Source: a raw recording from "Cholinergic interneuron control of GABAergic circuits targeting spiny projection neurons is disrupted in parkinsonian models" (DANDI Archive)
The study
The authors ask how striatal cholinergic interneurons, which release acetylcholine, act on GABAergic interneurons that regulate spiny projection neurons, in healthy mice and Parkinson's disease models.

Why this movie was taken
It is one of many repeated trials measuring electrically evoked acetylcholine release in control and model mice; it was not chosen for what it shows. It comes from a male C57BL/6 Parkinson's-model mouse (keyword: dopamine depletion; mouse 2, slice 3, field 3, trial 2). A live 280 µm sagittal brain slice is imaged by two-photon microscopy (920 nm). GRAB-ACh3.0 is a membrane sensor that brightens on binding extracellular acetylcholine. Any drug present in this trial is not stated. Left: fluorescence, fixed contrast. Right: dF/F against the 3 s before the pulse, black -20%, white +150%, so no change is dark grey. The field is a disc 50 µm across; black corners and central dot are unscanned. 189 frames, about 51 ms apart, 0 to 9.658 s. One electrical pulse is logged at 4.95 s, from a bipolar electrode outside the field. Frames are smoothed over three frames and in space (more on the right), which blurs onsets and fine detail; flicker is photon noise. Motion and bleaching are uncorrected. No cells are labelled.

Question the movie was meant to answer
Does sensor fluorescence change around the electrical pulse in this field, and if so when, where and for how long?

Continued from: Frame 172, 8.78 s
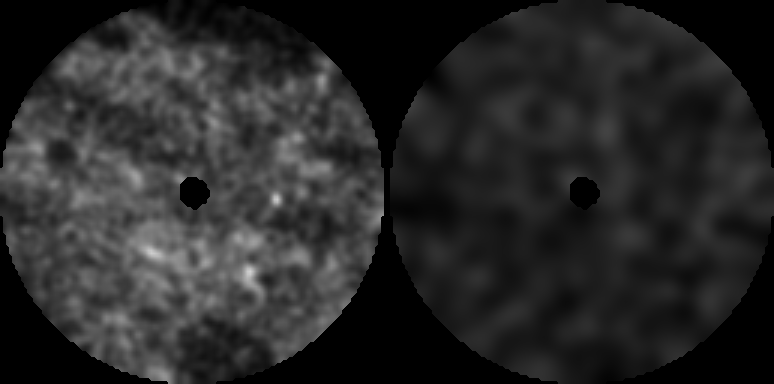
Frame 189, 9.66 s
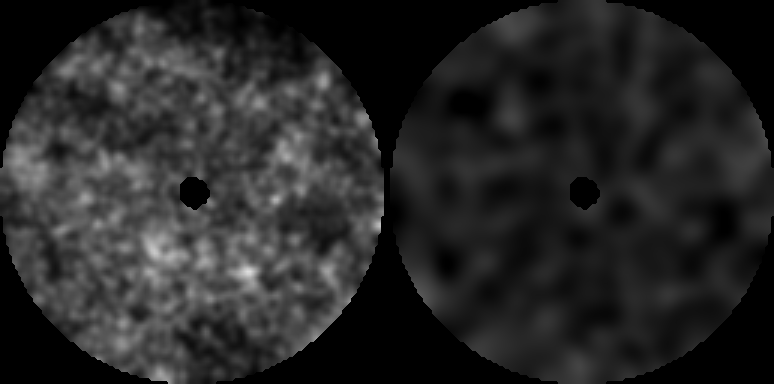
The neuropil stays at rest to the end of the recording, about 4.7 s after the pulse, with no second field-wide acetylcholine release and no sustained dip. The rim area that had darkened twice is back near rest by 8.94 s, and the sensor-bright structure nearby regains contrast by 9.09 s. Noise or a brief, reversible movement therefore explains both better than a local fall in acetylcholine or lasting focal drift. Another stretch of the rim on that side reads about +20% near 8.9 s and fades by 9.2 s, so small changes at the edge continue without the pulse. The stronger speckle at 9.66 s probably reflects fewer frames averaged at the end of the recording, since light and dark spots grow together.

Across the trial, the cholinergic axons gave one field-wide response: near-simultaneous release, a sensor peak within about 0.1 s of the pulse, half of it lost about 0.24 s later, and most tissue at rest within about 1 to 1.6 s. One side decayed with a shoulder and brightened twice more at its edge, returning to rest by about 7.4 s. Sensor unbinding and acetylcholine clearance both probably shape the tail. Whether dopamine loss altered its size or duration cannot be judged from one trial.

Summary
Striatal cholinergic interneurons spread dense axons that release acetylcholine. Acetylcholinesterase rapidly breaks it down, while GRAB-ACh3.0 in nearby membranes reports what binds, with a lag. From 0 to about 4.8 s the neuropil stayed at rest apart from a baseline slip of a few percent that other trials share. Sparse or tonic release could be hidden.

The sensor began to brighten in the frame at 4.88 s, which borrows signal from the scan spanning the 4.95 s pulse. The centre reached about +76% at 4.98 s and one side about +95% at 5.03 s, against about +45% at the opposite edge. The bright centre came first in four other trials too, so it reflects scan order, and many local terminals probably released almost together. The field mean fell from about +65% at 5.03 s to half that by about 5.27 s, +11% by 5.70 s and about +3% by 6.52 s. The strong side held near +40% from about 5.4 to 5.5 s before falling again, and its edge brightened locally by about 30% at 6.3 to 6.5 s and again near 6.9 s. The field then stayed at rest until 9.66 s, without a second field-wide response.

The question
Yes: sensor fluorescence rises around the pulse, and the movie answers this clearly for this field. The frame at 0.00 s shows rest, 4.93 s the rise, 5.19 s the broad decaying response, 5.70 s the small residue and 9.66 s the recovered tissue.

The answer on "where" is partial. Nearly all the neuropil responds, strongest on one side and weakly in the dim pocket near the lower edge. Smoothing and scan order prevent mapping of release sites. Exact latency is also unresolved, and the duration of about 1 to 1.6 s, longer at one edge, belongs to the sensor signal. One trial, with drug conditions unstated, cannot show an effect of dopamine depletion or prove that action potentials drove release.

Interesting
1. Neuropil beside the centre responded weakly although its resting fluorescence is among the brightest, while one side reached about +95%. Its absolute brightening was also smaller and faded faster than that of its surroundings. Fewer active terminals, faster clearance or unresponsive fluorescence could contribute. Confidence is moderate that the difference is real, low on cause. Repeat trials, a saturating acetylcholine application and later staining for cholinergic axons would test this.

2. The early decay, about 12 to 15% per frame, was slower than the 20 to 25% seen with the same sensor in three of four other trials. Sensor unbinding alone should not differ so much, and in other striatal slices blocking acetylcholinesterase lengthens this sensor's response (PMC13449880). Slower clearance or longer release in this slice is possible, as are temperature or drug differences. Confidence is moderate that unbinding is not the only limit. Decays across matched trials, with and without partial acetylcholinesterase inhibition, would test it.

3. The strong side's edge brightened twice more after 6 s, in raw fluorescence as well as ratio, without sideways movement of the tissue. Scattered spontaneous release by nearby axons could do this, and movement in depth remains the main alternative. Confidence that the change is real is moderate, in release low. A wider field and a second, acetylcholine-insensitive fluorophore would separate these, and would also explain the bright structure near the opposite edge that held above +70% until 5.45 s, then fell abruptly.

